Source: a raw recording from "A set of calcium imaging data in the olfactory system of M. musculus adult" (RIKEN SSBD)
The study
The authors use in vivo two-photon GCaMP imaging at several levels of the adult mouse olfactory system (sensory neuron cell bodies, their axon terminals in bulb glomeruli, and mitral/tufted cell dendrites and cell bodies) to compare activity during nasal airflow and during odors at several dilutions.

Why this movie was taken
It is one of a series of short scans of the dorsal olfactory bulb in an anesthetized mouse, recording ongoing activity in mitral/tufted cell dendrites in glomeruli with GCaMP3 (brighter when calcium rises). No odor is listed; sniff times and airflow condition are unknown. Both panels show the same 509 x 56 µm strip, 0.66 µm per pixel (enlarged 3x). Top: fluorescence, gray, fixed contrast, gamma 0.8, lightly smoothed. Bottom: dF/F against the whole-movie mean, blurred 5 µm, detector offset not subtracted: black no change, red +12%, yellow +32%, white +60% or more, blue -10%, cyan -20%. Because the baseline includes any active periods, blue need not mean inhibition. 120 frames, 0.061 s apart, 0.0 to 7.3 s. No motion or bleaching correction. No structures are labeled.

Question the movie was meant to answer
Without a listed odor, does calcium in mitral/tufted dendrites change over time, and if so where in the strip and with what timing?

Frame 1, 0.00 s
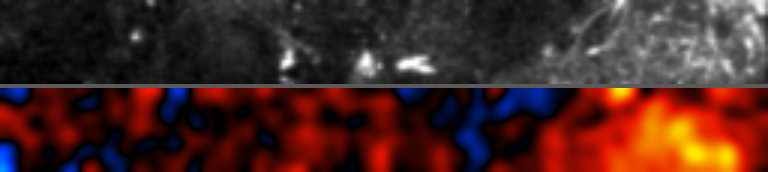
Mitral and tufted cells, the output neurons of the olfactory bulb, each send an apical dendrite into a glomerulus, where it branches into a tuft. There, axons of sensory neurons expressing one receptor type release glutamate onto the tufts, while local interneurons restrain both sides. Excitation opens calcium-permeable channels in the dendrites, and GCaMP3 brightens as calcium enters, with a lag of tens to hundreds of milliseconds. In other work, each inhalation can drive these cells even without added odor, because sensory neurons respond to airflow as well as odorants. This scan asks whether such ongoing activity appears here, and in which glomeruli.

At the start, one dendritic territory is already active. The dense, fibrous neuropil at one end of the strip, probably a glomerular tuft with a thin dendrite running into it, sits about 20–40% above its movie mean, strongest in its interior and weaker toward its edges. Calcium entry must therefore have begun before recording, so the onset is missing. Elsewhere, the sparse bright compact structures, perhaps somata or thick dendrites, stay near their means amid patchy noise, so brightness alone does not signal activity. One frame cannot separate a sniff-locked transient from spontaneous bursting or a sustained state.

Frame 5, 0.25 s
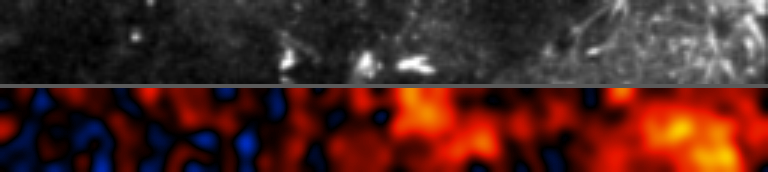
A second patch of neuropil begins to take up calcium while the first tuft stays active. The dim, fine-textured neuropil beside the brightest compact structure, mid-strip, hovers around 10% above its mean from 0.06 s, then jumps to about 20–25% within one scan at 0.25 s. The compact structure itself stays near its mean, which argues against tissue movement and suggests that calcium is rising in thin dendrites around it, probably the tuft of another glomerulus. A single high frame is only provisional evidence of an onset.

The first tuft peaks slightly at about 0.06–0.12 s and then eases, still 20–35% up in its interior. Its calcium is therefore outlasting any brief input, through continued firing, slow clearance or GCaMP3's own slow decay. If the second rise holds, the two territories are out of step: perhaps different receptor inputs respond at different latencies within one sniff, or each bursts independently.

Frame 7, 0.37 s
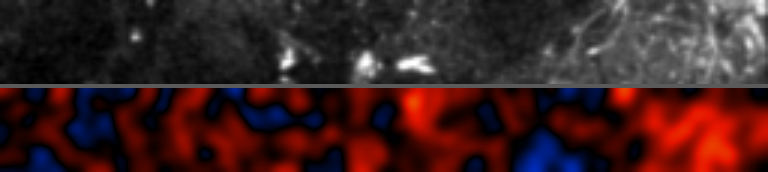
Calcium is now falling in the first tuft: its interior drops from about 15–25% above the mean at 0.25 s to roughly 10–15% at 0.37 s, with one interior patch lagging at 0.31 s. Calcium entry has probably slackened, letting pumps, exchangers and buffers bring the level down. The fall is smooth and takes a few tenths of a second, close to the 0.22–0.25 s fluorescence decays measured for GCaMP3 in heart muscle cells (PMC4630588), so it needs no added noise or focus change. Falling input cannot be told from added inhibition.

The mid-strip neuropil also dims, in steps. Its brightest patches go from about 20% at 0.25 s to 13% and then 12%, still above their level before the jump, while the compact structure stays steady. A brief calcium rise that is only partly cleared fits this, although the first step is fast for GCaMP3 and noise may have sharpened the peak. The two territories may therefore be out of step, the tuft having peaked a scan or two earlier. A small pocket at the near margin of the first tuft sits about 10% below its mean in both later scans; this could be local low calcium or noise, and does not demonstrate inhibition.

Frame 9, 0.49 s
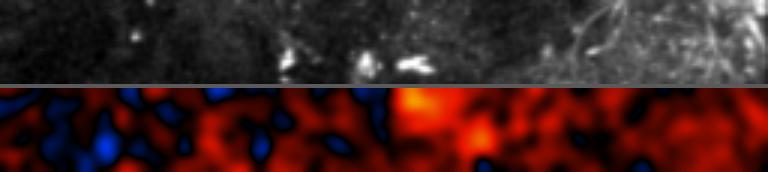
The dim neuropil beside the brightest compact structure takes up calcium again as the first tuft quiets, giving its first rise a second peak before the first had cleared. At 0.43 s, a patch on the side toward the first tuft rises from near its mean to about 20% and stays there in the next scan. At 0.49 s, the original mid-strip patch climbs to about 25% and broadens, while the compact structure stays steady. The same patches light up as at 0.25 s, which is hard to explain by noise and fits fine dendrites in one tuft receiving repeated, shared glutamate input.

The first tuft's interior has fallen to about 5–8%, consistent with continued calcium clearance. Later or repeated input to the mid-strip glomerulus could explain why the two territories differ in timing, but without sniff times so could independent bursting. The low pocket at the first tuft's margin vanished within one scan, favouring noise over inhibition.

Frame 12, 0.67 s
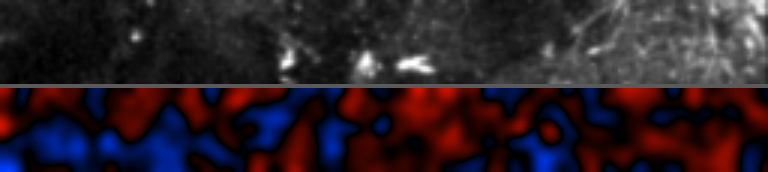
Calcium is now falling in both dendritic territories. The mid-strip neuropil beside the brightest compact structure drops from its peak at 0.49 s to about 15% at 0.55 s, keeps one warm patch at 0.61 s, and is only about 5–8% above its mean by 0.67 s. This stepwise decline over several scans supports a brief calcium rise in fine tuft dendrites, with entry slackening and clearance taking over. It is fast for GCaMP3, so noise probably exaggerated the peak. The last step may also include a slight focus or brightness change, because much of the dim far neuropil dips about 10% below its mean in the same scan.

The first tuft eases more slowly, from about 5% to 2% on average, having begun its decline earlier. The tuft peaked near 0.12 s, whereas the mid-strip dendrites peaked at 0.25 and again at 0.49 s. Different latencies or repeated input to one glomerulus, or independent bursts, would allow this. A low pocket reappears by the first tuft's near margin at 0.61–0.67 s, still no proof of inhibition.

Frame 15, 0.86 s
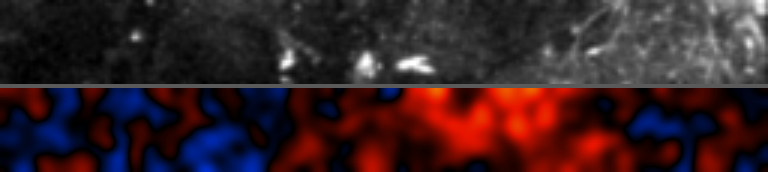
Calcium is rising again mid-strip, now over a wider stretch, while the first tuft's interior stays quiet. The neuropil beside the brightest compact structure climbs first, from about 5–10% above its mean to roughly 12–15% at 0.80 s. By 0.86 s the dim neuropil between it and the first tuft has joined, with patches near 20%. A faint lift across the far neuropil at 0.80 s was probably a brightness fluctuation, but it fades by 0.86 s while the mid-strip keeps rising, which favours local calcium entry.

The active stretch spans roughly 120–150 µm, wider than a typical mouse glomerulus, so it may hold neighbouring tufts or out-of-focus dendrites sharing input. The first tuft's near margin, low at 0.67 s, rises with it while the interior sits near its mean. That margin may therefore belong to a different territory, and its low pocket was not lasting suppression. A second rise about 0.4 s after the 0.49 s peak could be sniff-paced, but two rises cannot establish a rhythm.

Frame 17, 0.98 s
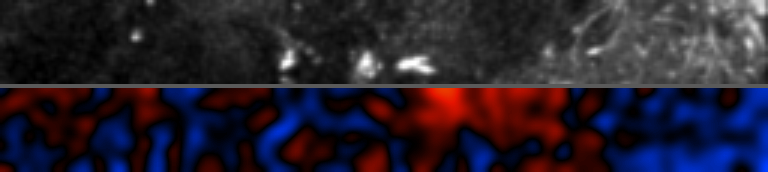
Calcium is falling across the mid-strip neuropil, but unevenly. The dim dendrites between the brightest compact structure and the first tuft drop from about 15–20% above their mean at 0.86 s to roughly 5–10% at 0.98 s, and those along one edge return to or below it. The patch beside the compact structure, which led the rise, reaches about 20% at 0.92 s and still holds near 15%. The broad active stretch may therefore contain more than one tuft, with input lasting longer in one, although noise in such dim tissue could also produce this unevenness.

The first tuft's interior slips from near its mean to about 5–10% below it at 0.98 s, while the far neuropil stays mixed around its mean, so a strip-wide dimming is unlikely. Its mean includes the early activity, so the tuft is probably nearing rest; added inhibition or a small local focus shift remains possible. It has not joined the second mid-strip rise, which argues against one synchronous drive shared equally by all territories.

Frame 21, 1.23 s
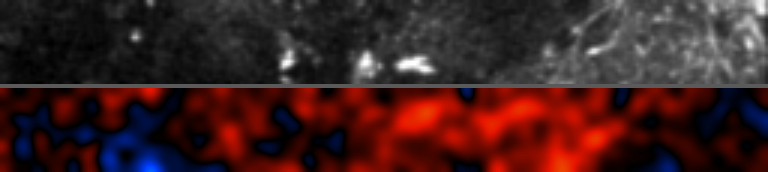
Calcium rises mid-strip for a third time, now starting at the first tuft's near margin. The earlier rise first finished clearing: by 1.10 s the neuropil beside the brightest compact structure is back around its mean. The margin is already about 10–12% up then, and reaches roughly 20% at 1.17 s. At 1.23 s the dim dendrites from there to the compact structure join, mostly 12–20% up. The lead has thus switched sides since 0.80 s, as neighbouring tufts with separate inputs could produce, though noise limits the ordering.

The first tuft's interior only recovers from about 5–10% below its mean to near it, supporting the idea that its margin belongs to another territory. A weak lift across most of the strip at 1.23 s probably inflates the rise.

Elevations near 0.49, 0.86–0.92 and 1.23 s, roughly 0.4 s apart, would suit breathing in an anesthetized mouse. Sniff-driven input is therefore more plausible, but breathing-linked focus shifts could share that rhythm.

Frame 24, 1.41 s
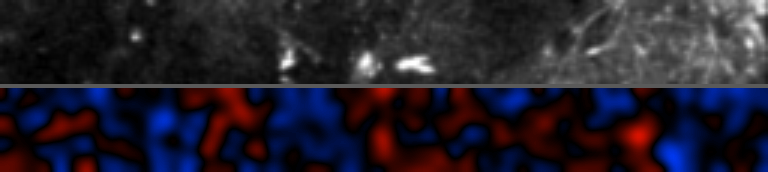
Calcium returns to baseline across the mid-strip dendrites, ending their third rise. The neuropil beside the brightest compact structure still holds about 15% above its mean at 1.29 s, while the stretch toward the first tuft has already begun to ease. Both drop to roughly 5–10% at 1.35 s and sit near their means by 1.41 s, as expected if glutamate input stops and pumps and exchangers clear the calcium. The fall is again fast for GCaMP3, and the far neuropil also slips, so a strip-wide dimming or focus change probably exaggerates the last step.

The first tuft's interior stays close to its mean or slightly below it, having shared little of this rise. Three rise-and-fall cycles about 0.37 s apart match the 2–4 Hz breathing of anesthetized rodents (PMC7378796), which favours sniff-paced input. The tissue sways sideways at a similar pace, by no more than about 0.3 µm. So small a movement should change the dim mid-strip signal by well under 1%, far too little to make these rises. Breathing-linked focus change remains a rival, but the textured tuft interior and compact structures show no comparable cycling.

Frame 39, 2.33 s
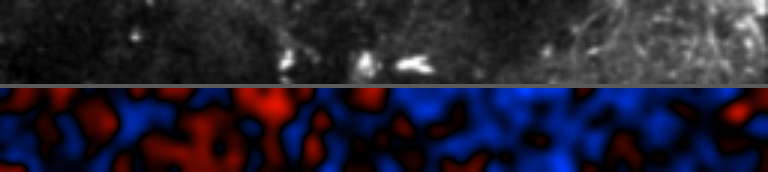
Calcium in the mid-strip dendrites settles to a low level, and the strong cycling fades. A weak fourth rise appears at 1.59 s, when the neuropil between the brightest compact structure and the first tuft's near margin reaches about 10%. It comes roughly 0.36 s after the third rise, but breaks up by 1.72 s. From 1.84 s this territory drifts down, sitting mostly 5–10% below its mean at 2.02–2.33 s. That is probably its resting level, because the mean includes the active periods, and it does not require inhibition.

No comparable rise appears near 2.0 or 2.3 s, although a very small or brief one could be missed. Weakening sniff-paced input, intermittent bursting or irregular breathing would all fit. Constant breathing-linked focus shifts should have kept producing rises of the same size, so that rival weakens.

The first tuft's interior only fluctuates around its mean, without its early activity. Scattered far-neuropil patches reach about 10–15% at 2.33 s, which argues against strip-wide dimming but is not yet a distinct event.

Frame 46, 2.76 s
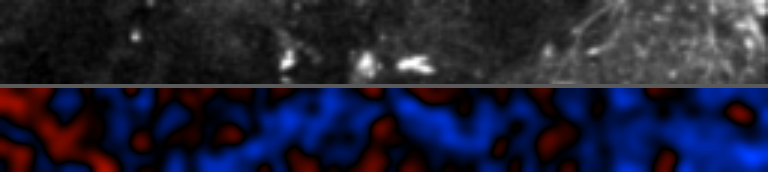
The mid-strip dendrites make one more small calcium rise and return to rest. The neuropil beside the brightest compact structure climbs from about 5% below its mean at 2.33 s to patches of 10–12% above it at 2.45 s. It holds that level for a second scan, keeps a weaker, patchier lift at 2.58 s, and falls to about 5% below by 2.76 s. The patch covers much of the ground that rose at 0.25 and 0.49 s. The average change, roughly 7–8 points held for two scans, exceeds the flicker of equally large stretches of far neuropil, which keeps changing place. A brief glutamate input to this tuft is therefore likely, though weaker and narrower than the early ones, and one isolated rise does not show that the strong cycling has returned.

The first tuft's near margin does not join until 2.58 s, when it only returns toward its mean. The tuft's interior sits mostly below its mean, by about 5–10% at 2.76 s. Its calcium has probably settled at rest, since the early activity raised its mean; added inhibition is not needed. Much of the strip dips in the last scan, so a slight brightness or focus change may deepen these low values.

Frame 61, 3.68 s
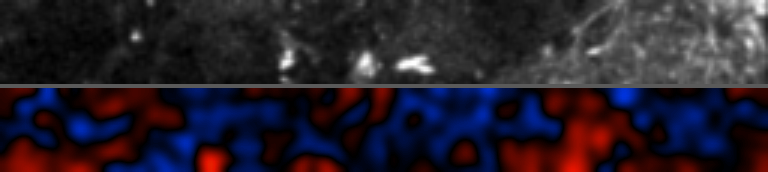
The near margin of the first tuft shows small, local calcium rises while the tuft's interior stays at rest. The margin neuropil, where the thin dendrite enters, is raised in patches of about 10% at 2.94 and 3.07 s, falls back near or below its mean by 3.19 s, and is up again by similar amounts at 3.68 s. The interior remains mostly a few percent below its mean, which supports the earlier view that the margin belongs to another tuft, probably receiving weak glutamate input of its own.

The mid-strip dendrites beside the brightest compact structure barely take part. A faint lift at 3.31–3.50 s covers them, the margin and much of the strip outside the first tuft, so part of it is probably a brightness fluctuation. The earlier broad co-activation has not returned.

If that faint lift is counted, the rises come about 0.3–0.4 s apart, close to the earlier pace; if not, they are 0.6–0.7 s apart. They are too small to settle which. Sideways tissue movement is too slight to produce them, but a small focus change at this sloping edge could.

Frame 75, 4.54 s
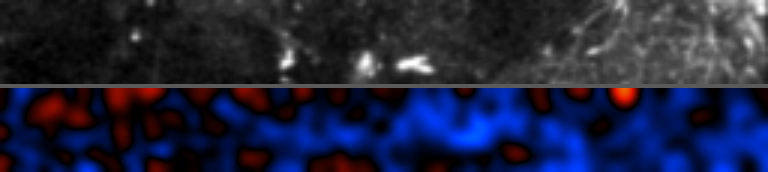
The mid-strip dendrites sink to their clearest low of the movie so far, suggesting that excitatory input has largely paused. The margin's last rise first runs its course: it is broadest at 3.74 s, spreads at 3.80 s toward the dim neuropil between the brightest compact structure and the first tuft, and clears by 3.86–3.93 s, as a short calcium transient would. From 3.99 s low patches spread and persist, reaching about 10–15% below the mean by 4.54 s. The compact structure stays near its mean until a slight dip in the last scan and the far neuropil is mixed, so bleaching or strip-wide dimming cannot explain most of the fall. This is probably resting calcium seen against a mean raised by the early bursts; extra inhibition is possible but not needed.

The first tuft's margin also falls to about 5–10% below its mean. Only a small spot on the thin dendrite, at the scan's edge, brightens, from about 13% at 4.42 s to 20% at 4.54 s. It lies where the dendrite was brightest while the first tuft was active at the start, and the tissue shifts by no more than about 0.2 µm, so local calcium entry is more likely than sideways movement. A focus change on this bright process is not excluded, since the surrounding tuft stays quiet.

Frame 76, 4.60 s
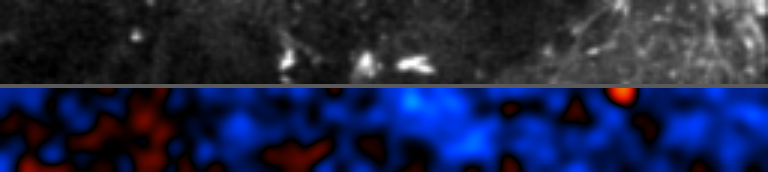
The mid-strip dendrites and the first tuft both remain at low calcium, with no new wave of excitation in this single scan. The neuropil beside the brightest compact structure is about 10–15% below its mean in its deepest patches, a shade lower than before. The first tuft's interior is a little more evenly low, about 5–10% down, but that change is no larger than its usual scan-to-scan flicker. Both territories are probably resting between bouts of glutamate input; nothing here requires extra inhibition.

The spot on the thin dendrite at the scan's edge stays about 20% up. It has climbed over four successive scans without the process shifting sideways, so random noise and lateral movement are both unlikely, and local calcium entry sustained by GCaMP3's slow decay is the better reading. The adjoining margin and tuft do not join it, so the calcium may belong to a single dendrite; a small focus change on this process remains possible.

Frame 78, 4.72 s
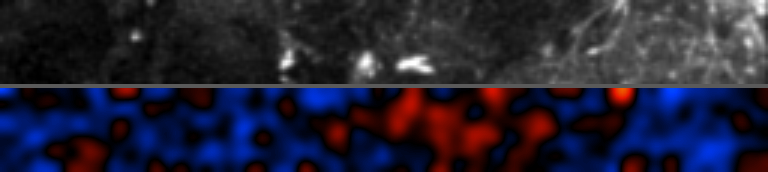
The mid-strip dendrites abruptly take up calcium again, ending their long low. At 4.66 s the neuropil beside the brightest compact structure is still about 10% below its mean; one scan later it is mostly 5–10% above. The change averages about 11 points beside the compact structure and reaches roughly 20 in places. It weakens toward the first tuft's margin but spans much of the stretch that cycled earlier. The compact structure itself, the first tuft's interior and the far neuropil do not join, which argues against strip-wide brightening.

A shared burst of glutamate input to these tufts is the likeliest cause, and a rise within tens of milliseconds is plausible for GCaMP3, which rose in 44–60 ms in heart muscle cells (PMC4630588). Release from inhibition or a local focus shift could look similar, and a single scan needs confirming. More than 2 s have passed since the last mid-strip rise, at 2.45 s, so strong input is intermittent here rather than arriving with every breath.

The thin-dendrite spot peaks near 30% at 4.66 s, then eases to about 20%. It shows no accompanying sideways shift, which favours calcium over lateral movement.

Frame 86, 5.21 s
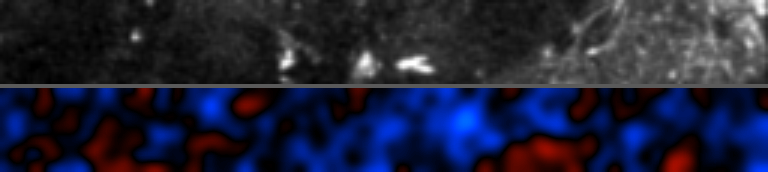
The mid-strip dendrites complete a brief calcium rise and return to rest, confirming the event suspected at 4.72 s. The neuropil beside the brightest compact structure stays about 5–10% up at 4.78 s, eases to about 2–5% by 4.91 s and breaks up at 4.97 s. It is mostly 5–10% below its mean by 5.21 s and up to 15% below in places, so input probably lasted only a few hundred milliseconds before clearance took over.

The first tuft's near margin rises as this territory falls: patches reach about 8% at 5.03 s and about 10–12% in its lower part at 5.09–5.21 s, while most of the interior stays low. A delayed input to a separate tuft could explain this order; the tissue's slight sideways sway is too small to do so, but a focus change at that sloping edge could.

The thin-dendrite spot fades from about 20% at 4.78 s to 10% around 5.0 s and is gone by 5.21 s, a decay of a few tenths of a second as GCaMP3 would show after calcium entry stops. Meanwhile one small bright punctum deep in the first tuft becomes about 20–25% brighter and stays so, although its surroundings do not. It may be a single dendritic branch or swelling with raised calcium, or one that has moved slightly into focus.

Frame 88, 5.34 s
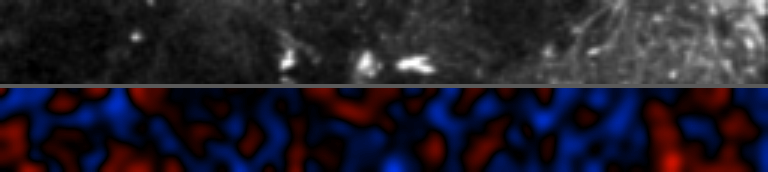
The mid-strip dendrites drift back from their low toward their movie mean, but without a clear new calcium rise. The neuropil beside the brightest compact structure stays mostly about 5% below its mean at 5.28 s, then breaks into small patches on either side of it at 5.34 s. A weak input may be starting, but the one-scan lift is far smaller and less coherent than the jump at 4.72 s, so noise or a slight brightness change is enough to explain it.

The small bright punctum deep in the first tuft stays raised through all three scans, and at 5.34 s a faint band across the neighbouring tuft joins it. The tuft's interior as a whole only returns to about its mean. A few branches receiving modest glutamate input could do this, with the punctum as one of them in cross-section. A slight focus change would also brighten one small structure more than its surroundings, so this is a weak case for branch-specific calcium. Meanwhile the near margin loses its rise, shrinking at 5.28 s and gone by 5.34 s.

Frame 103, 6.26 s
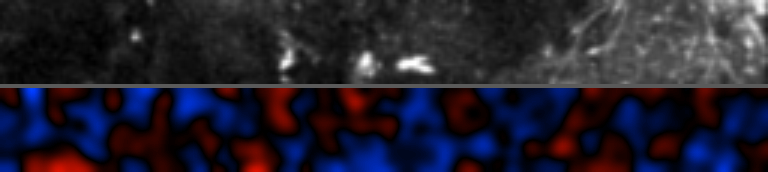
The mid-strip dendrites mostly stay at low calcium, with only a weak, local rise toward the first tuft. At 5.52 s the near margin and the dim neuropil beside it are about 8–12% above their means in patches. By 5.64 s the margin is low again, leaving faint patches nearer the compact structures, and from 5.77 to 6.13 s most of this stretch sits about 5% down. A small glutamate input is possible, but the rise lacks the breadth and coherence of the 4.72 s event, so I would not count it as another burst. Slight margin warming at 6.26 s is equally provisional.

The raised band across the first tuft at 5.34 s is gone by 5.52 s, the punctum within it has faded almost to its usual level, and the interior is mostly low at 5.64–5.77 s. Whatever raised them was local and short-lived, and one occurrence cannot separate calcium in a few branches from a focus change. Far-neuropil patches keep reversing sign without settling anywhere, as expected from noise in dim tissue rather than alternating excitation and inhibition.

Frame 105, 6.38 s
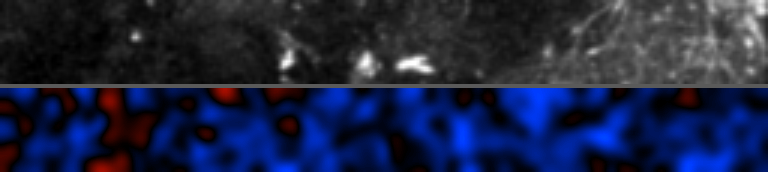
The mid-strip dendrites and the first tuft both sit at low calcium, with no new excitation. The slight margin warming at 6.26 s mostly disappears by 6.32 s, leaving only a small patch at its outer edge that is gone by 6.38 s, so it was probably flicker or slight movement rather than the start of a burst. The dim neuropil between the brightest compact structure and the tuft falls first, to about 10–13% below its mean in places at 6.32 s, and the low then spreads through the margin and most of the tuft's interior.

Resting dendrites between bouts of glutamate input would look like this. However, by 6.38 s the low also reaches the neuropil around the other compact structures and much of the far neuropil, where only scattered raised patches remain. A small strip-wide dimming or focus change therefore probably deepens the last step, and shared inhibition is not needed to explain it.

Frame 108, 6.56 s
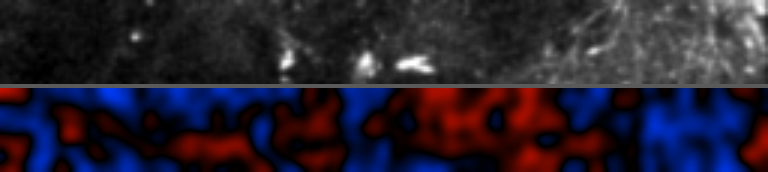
The mid-strip dendrites take up calcium again, probably starting another burst. They are still mostly 5–10% below their mean at 6.44 s. At 6.50 s, patches between the brightest compact structure and the first tuft turn positive, and by 6.56 s most of the neuropil from beside that structure into the tuft's near margin is about 5–10% up. Successive scans building over the stretch that rose at 4.72 s suggest shared glutamate input to these tufts, although release from inhibition could look the same. The rise is more gradual than the earlier jump, and noise limits any claim that it spreads from one place.

The first tuft's interior stays mostly 5–10% low, again separating it from its margin. Weak lifts near another compact structure and in the far neuropil mean a small brightness or focus change may add to the rise. About 1.8 s after the previous burst, this supports intermittent input more than a steady sniff rhythm.

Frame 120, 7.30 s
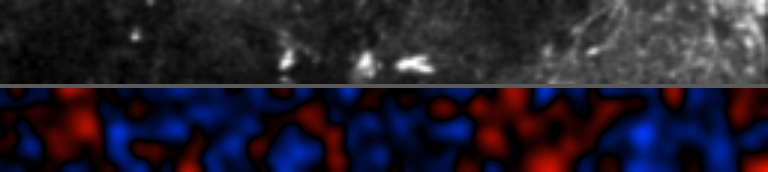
The first tuft's interior takes up calcium again just as the mid-strip rise fades, its most coherent activity since the opening seconds. From about 5% below its mean at 6.56 s, it climbs through zero at 6.63 s to a peak at 6.75 s, about 5% above on average with patches near 10–12%, and is back around its mean by 6.93 s. The low interior at 6.56 s was therefore lagging the mid-strip dendrites by about 0.2 s. Separate glutamate inputs with different latencies could explain this; the tissue shows no sideways shift large enough to imitate it, though a focus change is not excluded.

The mid-strip dendrites quiet by 6.75 s beside the brightest compact structure, then rise again over most of their stretch at 6.87–6.93 s. Both territories are low at 7.12–7.18 s, and a weaker, patchy mid-strip and margin lift at 7.24–7.30 s is cut off by the end. These late rises come roughly 0.31–0.37 s apart, close to the early pace, so sniff-paced input may have resumed, though their size is near noise.

Overall, calcium did change without a listed odor: strong early tuft activity, early mid-strip cycling about 0.37 s apart, isolated rises at 2.45 and 4.72 s, and a late cluster. Breath-paced input is the likeliest drive of the cycling, but no sniff record proves it.

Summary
Mitral and tufted cells send apical dendrites into glomeruli, where sensory axons excite their tufts with glutamate and local interneurons restrain them. Calcium entering the excited dendrites brightens GCaMP3. Here, two neighbouring dendritic territories behaved differently. The first tuft was already active at 0.00 s, 20–40% above its movie mean in its brightest parts, peaked near 0.12 s and quieted by about 0.7 s, decaying over about 0.3 s as GCaMP3 would. The dimmer mid-strip dendrites, extending into that tuft's near margin, rose and fell around 0.25 and 0.49, 0.86–0.92 and 1.23 s, with a weak further rise at 1.59 s. They then settled low, apart from small lifts, brief rises at 2.45–2.58 and 4.72–4.91 s, and a late cluster at 6.56, 6.87 and perhaps 7.24 s. The first tuft's interior joined with a modest rise at 6.69–6.81 s. Intermittent glutamate input, followed by calcium clearance, probably explains these events. The lows are probably rest measured against a mean raised by activity, with a little slow dimming, so they do not require inhibition.

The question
Largely answered for whether, where and when; not for why. Calcium did change without a listed odor: the first tuft is high at 0.00 s and low by 2.76 s, while the mid-strip dendrites are broadly raised at 0.86 s and low at 5.21 s. The rise between 4.66 and 4.72 s is the clearest later onset, because the compact structures, the tuft interior and the far neuropil did not join it. The far neuropil showed no convincing event. After 0.49 s the early mid-strip peaks came about 0.37 s apart, and the margin kept a much weaker modulation near 2.8 Hz to the end. Breathing of anesthetized rodents is 2–4 Hz (PMC7378796), the tissue here sways by up to 0.3 µm at about 2.8 Hz, and single glomeruli in three other odor-free scans cycle at 2.7–2.9 Hz. Breath-paced input is therefore likely. Sideways movement is too small to make the rises, but without sniff times or depth information a focus contribution cannot be excluded. All four scans also begin raised, so part of the opening activity or brightness may be tied to the start of scanning.

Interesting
1. The first tuft's margin often rose with the mid-strip dendrites while its interior stayed quiet (0.86, 1.23, 6.56 s). They may belong to different glomeruli; the active stretch, up to about 145 µm, exceeds the 78 µm median effective diameter of mouse glomeruli (PMC12686850). Moderately sure they differ, less sure of the boundary. Test: map odor responses and trace dendrites in a z-stack.

2. The early rises, about 0.37 s apart, faded after 1.59 s, but a faint rhythm of similar pace survived in the margin and the last three mid-strip rises were again 0.31–0.37 s apart. Breath-paced input may have weakened and partly returned rather than stopped. Moderate confidence in the rhythm, low in its cause. Test: record respiration and longer scans, stop nasal airflow, and block glutamate receptors locally.

3. The brightest compact structure changed by only a few percent while surrounding dendrites rose. It could be a soma or thick dendrite of an inactive cell, or an unhealthy, indicator-filled cell that responds poorly. The lack of a large response is fairly secure; its cause is a guess. Test: trace it in three dimensions and stimulate it with odors or current.

